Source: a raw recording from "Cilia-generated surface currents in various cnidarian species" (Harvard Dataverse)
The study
The authors filmed live cnidarians of many groups (corals, anemones, octocorals, hydrozoans, jellyfish and others) after adding fluorescent beads, to trace any water movement along the body surface. There are usually three specimens or colonies per species; no treatments or controls are recorded.

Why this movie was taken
It is one recording of that survey, not chosen for what it shows. It films live Gorgonia ventalina, colony #1, a sea fan octocoral (a mesh of branches bearing tiny polyps). A concentrated suspension of 63-75 µm beads was applied; when is not recorded, so application may fall inside the excerpt. Beads are bright dots, clumps or clouds, and discs when out of focus; glow enlarges them. Colour video under red fluorescence lighting; no tissue stain is recorded and cilia are not labelled. The round black border is the edge of the optics. Orientation and scale are unknown. Excerpt from 12.0 to 41.9 s of a 46 s video, chosen for a steady view; 300 frames, 0.1001 s apart (one in 3 kept), shrunk 4.50x. Beads can also move by sinking, leftover flow from application or the animal's own movements, and can stick in mucus; whole-view shifts, focus or brightness changes can come from the camera or operator.

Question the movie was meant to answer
Do beads move along the surface of this colony, and if so where, in what direction and how fast?

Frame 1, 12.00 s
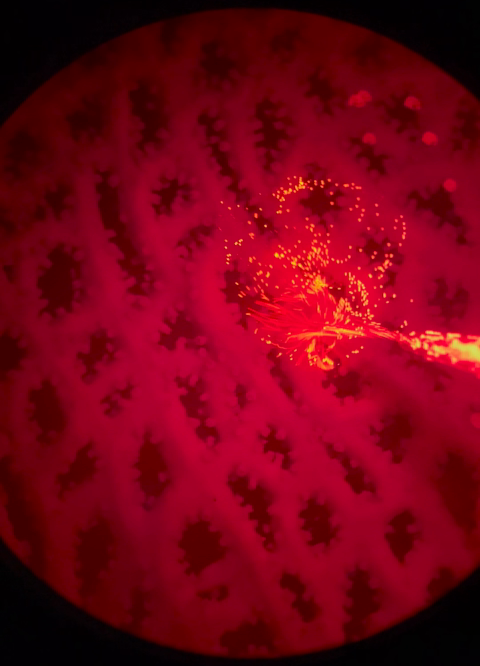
This sea fan is a colony of tiny, eight-tentacled polyps embedded in a shared tissue, the coenenchyme, which is stiffened by calcareous sclerites and stretched over a proteinaceous axis. Its branches fuse into a mesh, so in the sea water passes through the openings and brings food to the polyps. The small lobes that scallop the edges of nearly every opening are probably polyp mounds; no spread tentacles can be made out, so many polyps may be withdrawn, though this magnification could miss them. The tissue's own glow may come partly from the chlorophyll of symbiotic algae, which this species is known to host.

In many corals, epidermal cilia drive water and mucus along the surface, clearing sediment and thinning the boundary layer that limits gas exchange. The beads ask whether this octocoral does the same, or relies mainly on outside flow.

Right now the colony's own transport cannot be read. Beads are still being delivered: a dense stream narrows from what is probably a pipette tip, then fans into streaks over the mesh, as a jet would when it strikes a surface. Slower beads, seen as dots, already lie over branches and openings. The informative period begins once this forced flow dies away.

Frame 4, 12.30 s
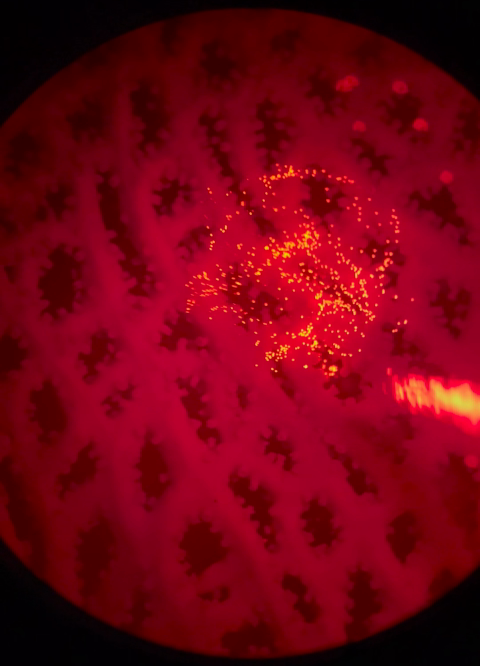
The forced flow is collapsing, but it still governs the beads, so nothing here can yet be credited to the colony's cilia. The jet onto the mesh stops within about 0.2 s as the pipette swings away, and most streaks shorten to dots. Beads this small have almost no momentum of their own, so their slowing reports the water slowing, probably through viscous drag against the coenenchyme and mixing into still water.

The decay is uneven. Beads at the leading side, opposite the pipette, keep sliding outward across an opening and onto the next branch, while those nearest the delivery site are almost still. Farther off, the beads around the upper opening and several defocused beads, presumably at another height, also move outward but toward the upper margin, at a wide angle to the leading beads. The mesh stays put, so this spread suggests residual bulk flow fanning out from the jet rather than transport along the tissue.

Many beads remain visible over openings, with no obvious rapid drainage through the mesh. The polyp mounds show no visible contraction in response to the jet.

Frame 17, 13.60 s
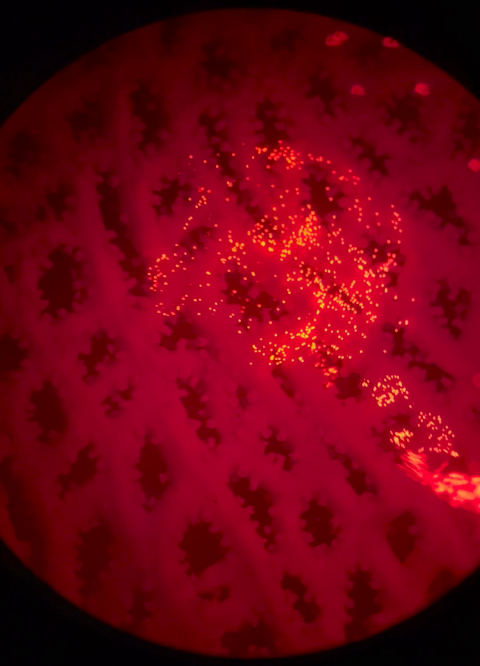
Delivery has resumed, so the water around this colony is still being forced and ciliary transport remains hidden. From about 13.0 s the retreating pipette releases further pulses, leaving small ring-like clusters over neighbouring branches. The ring shapes probably form as each puff strikes the coenenchyme and turns outward along it. The first new cluster barely moves at first, then shifts slightly as later puffs arrive behind it, suggesting that new flow nudges it.

In the original patch, the leading beads travel most of an opening's width in 1.3 s, whereas those nearer the pipette stay almost in place over the tissue. Beads at the upper margin creep outward. The defocused beads also diverge, one heading for the side margin while the rest move toward the upper margin. This spread, extending to another focal level, fits decaying jet flow better than one ciliary current. Beads near rest may lie in slow water near the surface or be caught in mucus. The polyp mounds still show no visible contraction.

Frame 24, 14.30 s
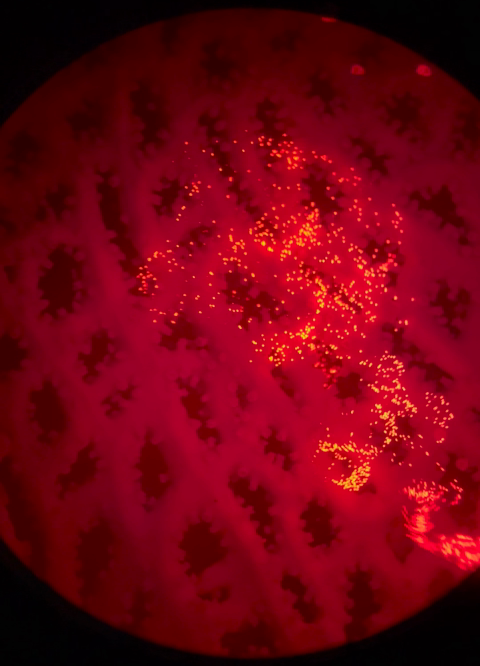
The colony's own transport is still masked, because water is being pushed over the coenenchyme faster than any surface current could be read. One puff strikes a branch near 13.8 s, detaches by 14.0 s and opens into a curved band, and another arrives by 14.2 s and hooks back on itself. Such curling probably reflects water rolling up against the tissue. The earlier ring-like clusters stretch across an opening, merge and shift away from the newer puffs, which strengthens the case that new flow drives them.

In the original patch, the leading beads still fan outward, but more slowly than before, while those over the middle branches hardly move. The defocused beads near the far margin travel about twice as far as these leading beads. If they lie above the fan, this fits water slowed by drag near the tissue; cilia cannot be judged from it. The mesh and polyp mounds show no visible contraction.

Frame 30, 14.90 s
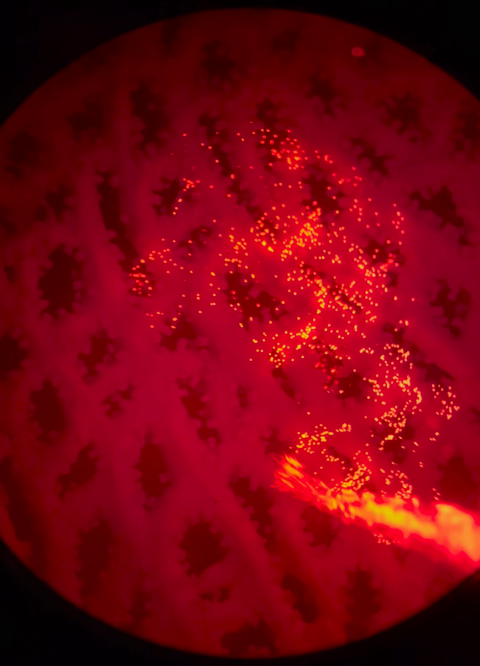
A stronger jet now drives water across the coenenchyme, so this interval still says nothing about the colony's own cilia. From about 14.6 s the dense front accelerates, and by 14.9 s it is covering roughly an opening's width every 0.1 s as it passes over branches and openings alike. The hooked puff had loosened into scattered beads before the jet overran it. The far limb of the curved band shifts away from the pipette while its near limb hardly moves, and this begins before the jet reaches it, so leftover flow or water pushed ahead of the front could be responsible.

In the original patch, the leading beads creep only slightly outward and those over the middle branches stay nearly still, so the new flow has not visibly reached them. The defocused beads slide toward the far margin about three times as far, still consistent with faster water above slow near-tissue water. The polyp mounds show no visible contraction.

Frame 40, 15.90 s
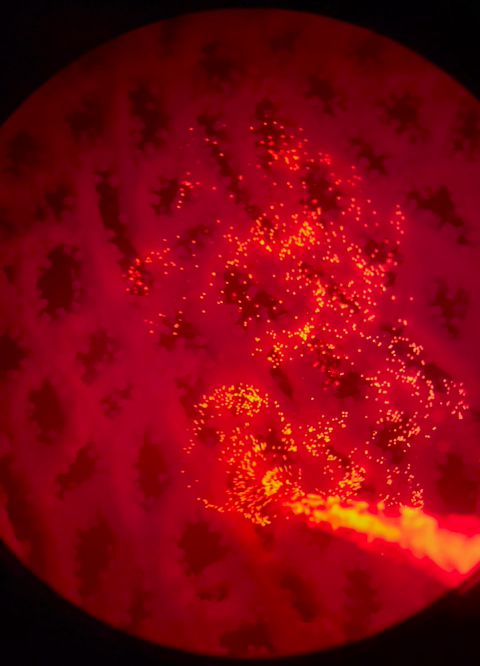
The coenenchyme and its mesh are acting as a passive wall against forced water, so the colony's own transport still cannot be read. The fast front brakes sharply and rounds into a ring by 15.1 s. A second pulse joins it by 15.4 s, and the loop widens across neighbouring branches and openings while its outer edge slows about threefold. A further jet hits its near side at about 15.7 s, and by 15.9 s bead streaks radiate from that spot. This radial splay fits a jet striking the fan and spreading along it, rather than cilia driving one direction. The beads remain visible where the loop crosses openings, so rapid drainage through the mesh is still not evident.

The older curved band loosens and drifts away from the pipette. Leading beads in the original patch creep outward, and those over its middle branches barely move, whereas a defocused bead goes several times farther and leaves the view, again fitting slower water near the tissue. The polyp mounds show no visible contraction.

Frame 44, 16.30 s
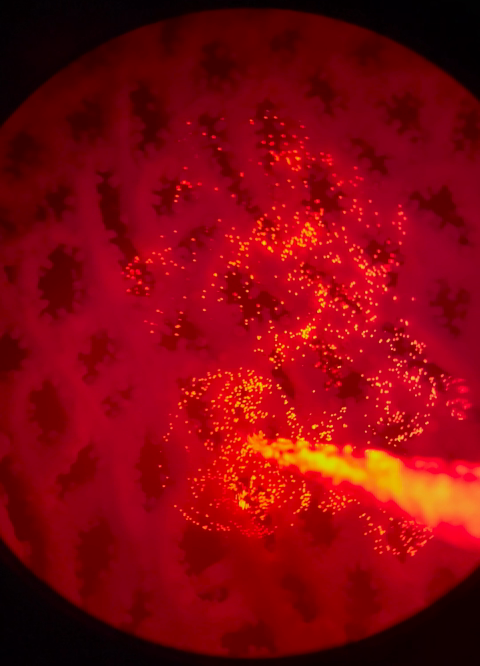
Water is still being forced over the coenenchyme, and now from a moving source, so any ciliary transport stays hidden. The streaks radiating from the last impact shorten to dots by about 16.1 s, leaving a rounded swarm on the near branches. The pipette then sweeps sideways, and its jet lands between this swarm and the older loop, which keeps widening. That the spreading centre moves with the pipette, not with any feature of the tissue, strengthens the case for impinging flow.

At the margin nearest the pipette, a group of beads blurs within about 0.2 s, stretching outward as well as broadening, while neighbours stay sharp. The beads may have been lifted toward or away from the fan, but so local and sudden a blur could equally come from something in the water above them bending the light, such as mucus or poorly mixed pipette water. It is therefore no evidence about surface transport.

Other beads emerge behind the sweeping pipette, perhaps previously hidden beneath it or dragged along. In the original patch, beads over the middle branches remain almost still and those at its outer edges creep slightly. The polyp mounds show no visible contraction.

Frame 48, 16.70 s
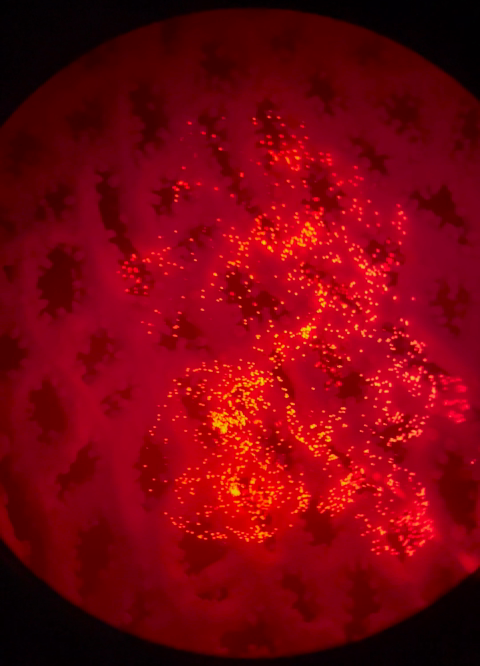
The sea fan is moving from forced flow into decaying flow, but transport by its own cilia still cannot be separated out. The jet breaks off by about 16.5 s as the pipette pulls back, and by 16.7 s only a glow remains at the edge of the view. Beads at the last impact site shorten from streaks to dots, yet their dense clump keeps sliding over the coenenchyme in the jet's direction. The swarm's outer edge also creeps outward, so leftover momentum in the water is the likely driver.

Along the pipette's exit path, beads appear over branches and an opening, some slightly streaked. They were probably uncovered, or drawn along in the wake. Beads over the original patch's middle branches stay almost still, while its leading beads shift only slightly.

The tissue exposed as the pipette leaves shows openings still scalloped by polyp mounds, with no visible contraction. If delivery has truly ended, movement that outlasts this decay and follows the tissue would be the first useful sign of ciliary transport.

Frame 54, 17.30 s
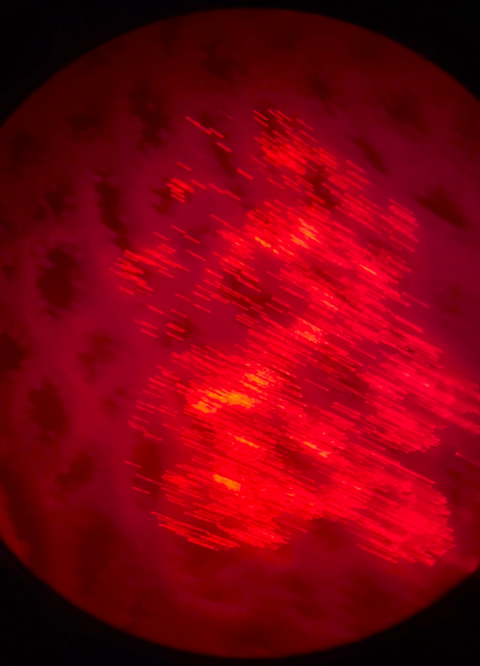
The sea fan's water is quieting, and the sudden streaks at 17.30 s are not ciliary transport. Near and far beads streak almost in parallel, by similar lengths, and the scalloped openings smear at the same moment, so the whole view has shifted against the camera. A fainter version occurs near 16.9 s, with streaks along the same direction. The fan's polyps could hardly jerk an axis-supported mesh this fast; a knock to camera or dish is likelier, and a knock to the dish could set the water moving again.

Between these jolts, the forced flow decays but has not ended. Most streaks over the swarm shorten to dots, yet its dense clump slides well over half an opening's width away from the pipette between 16.7 and 17.2 s, slowing about fourfold as it goes. A steady ciliary current would not brake like this; jet momentum being spent against the coenenchyme would. Beads over the original patch nearly hold their places on branches and openings alike, and no new jet crosses the mesh. Any steady surface current there is slow enough to escape notice over about half a second, though that is too short to exclude one. Before the smear, the polyp mounds show no visible contraction.

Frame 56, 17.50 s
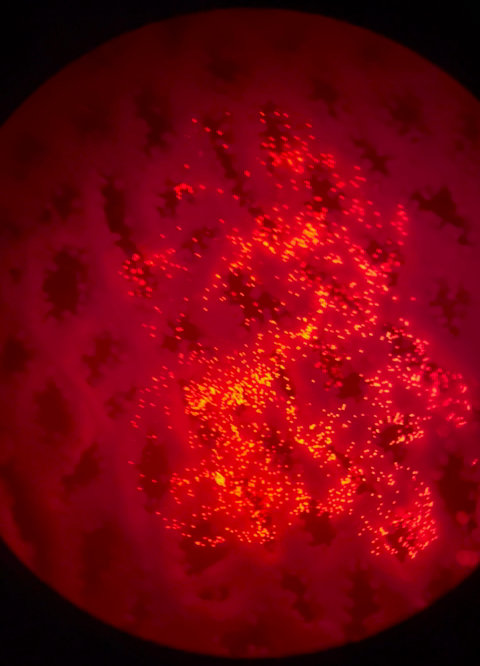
The sea fan and its beads are returning together, which supports my reading of the last streaks as movement of the whole view. By 17.40 s beads across part of the mesh are dots while the rest are still streaks, probably because the camera reads the image progressively as the shift ends. At 17.50 s the beads are nearly dots, but mesh and beads alike still sit about a sixth of an opening's width from where they were before the jolt, so the return is not quite complete.

Relative to the mesh, the original patch and older loop have kept their places, so the jolt did not noticeably wash beads off the coenenchyme there. The swarm's dense clump is the exception: it has spread and slid from its branch over the adjoining opening, in the direction it was already moving, so leftover jet flow is the simplest cause.

Beads over several openings look softer and dimmer than those on neighbouring branches. They probably lie at another depth, perhaps sinking into the mesh, though the darker background could add to the contrast. Beads still visible over openings may thus be passing below branch level. No polyp contraction is visible. Two-tenths of a second is too short to reveal slow ciliary transport.

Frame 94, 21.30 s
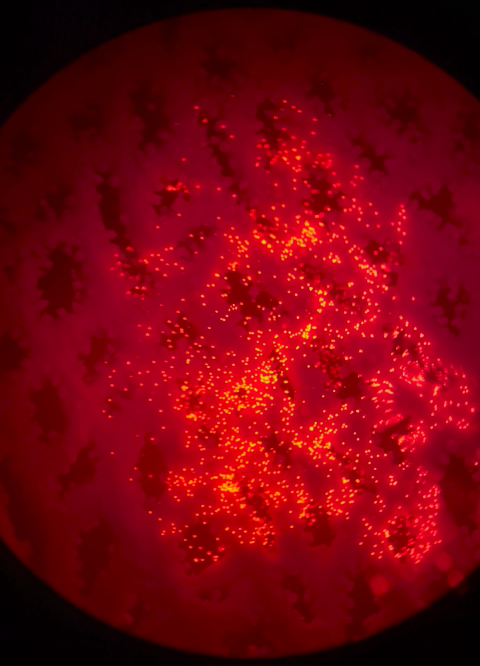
Beads are now slowly separating over the sea fan: those on the coenenchyme mostly stay put, while the openings gradually lose theirs. Several openings within the swarm darken over about 2 s; across the openings beneath the swarm and loop roughly a fifth of the visible beads disappear, against about a twentieth on the branches between them. This fits beads settling into the mesh or slipping below branch level, with gravity or slow through-flow as the likely driver. It updates my earlier remark: rapid drainage was absent, but slow loss through openings now looks likely, although some beads may have shifted onto neighbouring branches.

The glow beside the older loop has another cause. Beads near the pipette-side margin start out blurred and sharpen, while those along the rim of the next opening, sharp until then, soften in turn. A patch of blur is therefore drifting over the mesh, more likely something transparent in the water than beads sinking at that rim.

The swarm's dense clump loosens over an opening, and its leading edge creeps about half an opening's width in 3.8 s. Large defocused beads near the margin travel severalfold faster, so water at another height is still moving. The creep could be ciliary, but residual flow explains both, and most branch beads show no common transport along the tissue. Static beads may be resting in slow water or held by mucus. No polyp contraction is visible.

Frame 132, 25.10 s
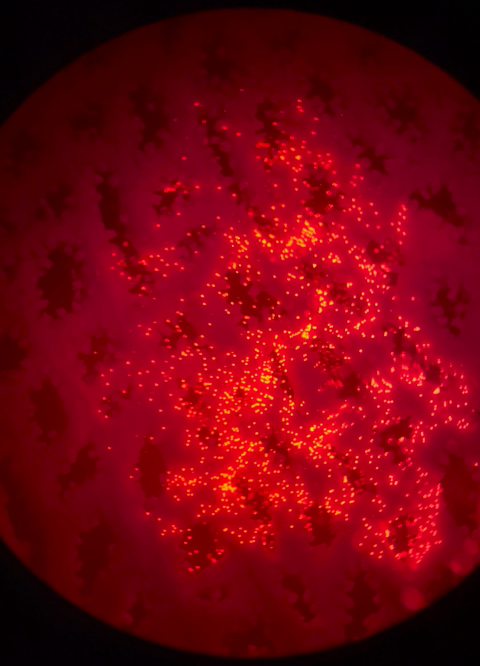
The sea fan's surface looks close to still: the typical bead on the coenenchyme does not measurably shift over 3.8 s, and the swarm's leading edge creeps far less than in the preceding interval. About a tenth of the sharp beads do creep, mostly by a small fraction of an opening's width, and their headings lean away from the pipette side. This slowing, and that lean, favour residual flow over cilia, since steadily beating cilia should keep carrying free beads. It does not show that cilia are absent, because beads this heavy may rest on the tissue or be held by mucus that weak currents cannot move.

The openings continue to lose beads slowly, consistent with sinking below branch level; weak through-flow or sideways displacement remains possible. Beside the older loop, the beads left on the blurred rim sharpen again as the soft patch drifts off them onto the next branch, so their blur came from the light path rather than from sinking.

Off the focal plane the water still moves. One large defocused bead passes inward over the branch beads while another slides along the margin and slightly outward, so this flow has no single direction. No polyp contraction or tentacle extension is visible.

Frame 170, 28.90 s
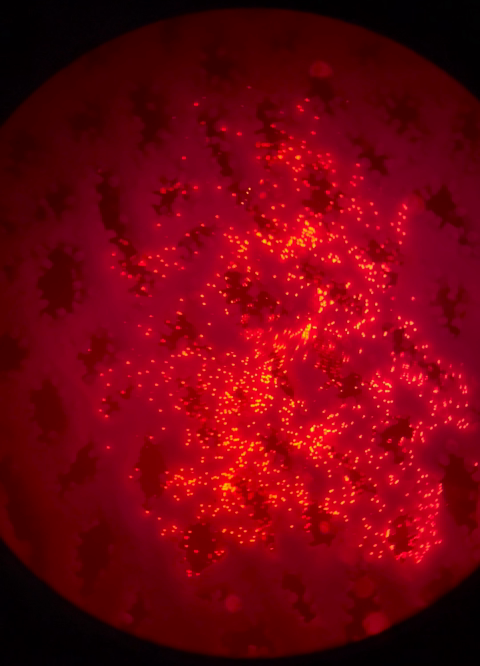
The sea fan's branch-surface beads stay in place almost everywhere, so 12 s after the last jet no shared current carries them along the coenenchyme. Any ciliary flow here is too weak to move beads of this weight, or they are held by mucus.

A few beads do travel. Three small, very sharp ones set off in file from beside a bead-covered branch near the middle of the mesh and pass toward the upper margin at nearly half an opening's width per second, straight past stationary neighbours. They look crisper than the resting beads, so they are probably suspended just above the tissue, though a local ciliary track cannot be excluded.

The drifting soft patch has moved on as well. It smears the beads in and beside an opening near the middle of the mesh from about 26 s, then those on the neighbouring branch by 27.6 to 28.9 s. Branch beads it passes reappear in much the same arrangement, so something transparent in the water, such as mucus, a small animal or poorly mixed pipette water, is bending the light; the beads themselves are not being carried.

Large defocused beads also move, on different headings. One drifts inward, crossing roughly an opening's width in 1.3 s, while another leaves over the upper margin. The inward one dims without its disc shrinking, so its height cannot be read. Residual flow at another height persists. The polyp mounds show no visible contraction.

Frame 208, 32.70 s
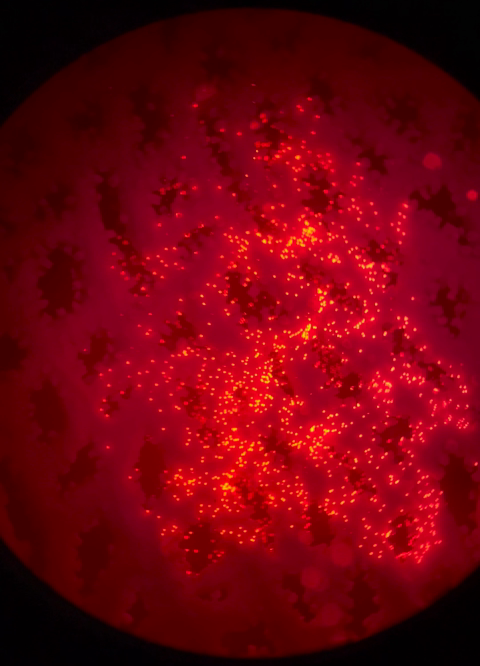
The sea fan still shows no shared current along its coenenchyme about 16 s after the last jet: most branch beads keep their positions, and the openings stay scalloped with no visible polyp contraction.

The exception is a few small, sharp beads that drift steadily across a branch toward the upper margin, covering roughly an opening's width in 3.8 s past stationary neighbours. A short ciliary track is possible, but they look crisper than the branch beads, so they are more likely suspended at another height. A few softer beads in the opening ahead also shift the same way, which favours weak bulk flow.

A large defocused bead above another branch follows a similar heading but slows severalfold by 32.7 s, as expected if residual flow is fading or the bead is sinking into slower water. Others still drift inward from the opposite margin.

The smeared patch near the middle has largely cleared, with sharp beads in much the same arrangement. This favours something transparent passing through the light path over local bead transport.

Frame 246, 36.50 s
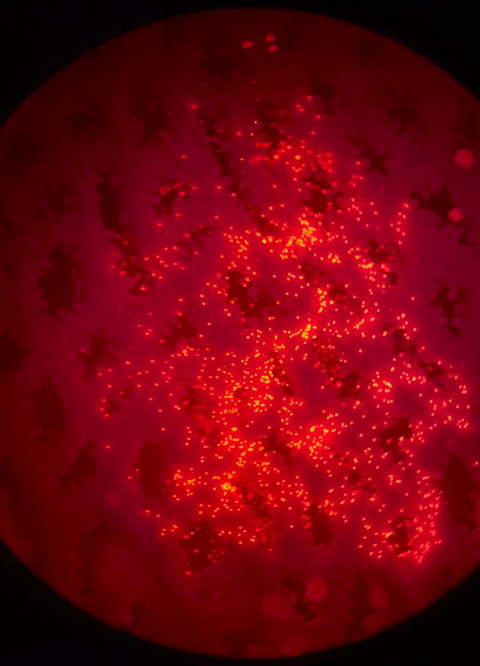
The sea fan's coenenchyme still shows no shared current about 20 s after the last jet: nearly all branch beads keep their places and spacing, and no polyp contraction is visible.

The water at other heights tells a different story. Three softly blurred beads leave the upper opening and glide more than an opening's width to the upper margin in a nearly fixed arrangement. A larger blurred bead covers a similar route about twice as fast, while a few small, sharp beads continue the same way more slowly. Blurred beads near the opposite margin now drift outward. Near one side margin, one bead moves outward while its neighbour moves inward. Such mixed headings and speeds, ignoring the mesh beneath, suggest slow recirculation, left over or from another outside disturbance, rather than organised ciliary transport.

That outward-moving bead appears to be the one I said was slowing; it speeds up again, so it was probably turning. Its growing blur weakens the case that it is sinking toward the fan.

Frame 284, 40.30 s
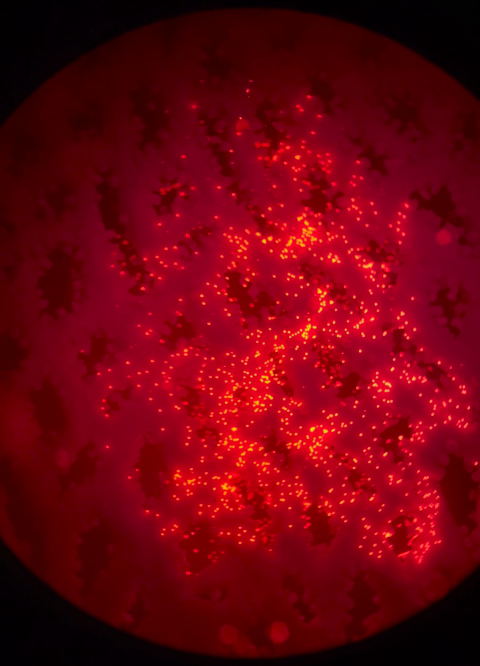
The sea fan's coenenchyme still carries no visible shared current: about 24 s after the last jet, nearly all branch beads hold the same arrangement. Loss through the openings also seems to have slowed. In a large opening beside the swarm, the softer beads keep their places, so they have probably lodged on rims or deeper tissue rather than continuing to sink.

The water off the focal plane is still moving in several directions. The trio leaves over the upper margin, and one blurred bead exits at the side margin while its neighbour continues steadily inward. Near the lower margin, two blurred beads slide together obliquely outward, roughly twice as fast as that inward-moving bead. This persistence weakens a simple picture of decaying jet momentum; thermal convection or dish disturbance could be sustaining slow circulation.

An opening near the lower margin looks clearer as a diffuse glow moves off it, which is better explained by out-of-focus material passing than by tissue change. No polyp contraction is visible. Weak ciliary flow, too gentle to move resting or mucus-held beads, remains possible.

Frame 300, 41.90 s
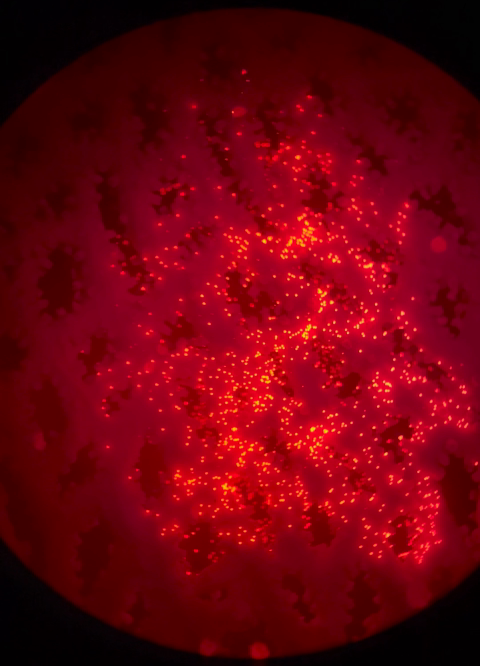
The sea fan ends the excerpt with no visible shared current along its coenenchyme: about 25 s after the last jet, branch beads keep the same arrangement, and beads lodged around the openings hold too. The polyp mounds show no visible contraction.

Only off-focus or apparently suspended beads travel. The two blurred beads near the lower margin keep their spacing and slide about half an opening's width obliquely outward in 1.6 s, while the inward-moving bead creeps roughly a third as far. Another blurred bead near the opposite side margin moves steadily outward on a different heading, and a few beads near the upper margin still drift upward. These paths cross branches and openings alike, so slow circulation in the surrounding water remains the best explanation.

For this colony, then, the excerpt gives no clear evidence of ciliary surface transport. Weak cilia acting only very near the epidermis, or unable to move settled or mucus-held beads, cannot be excluded.

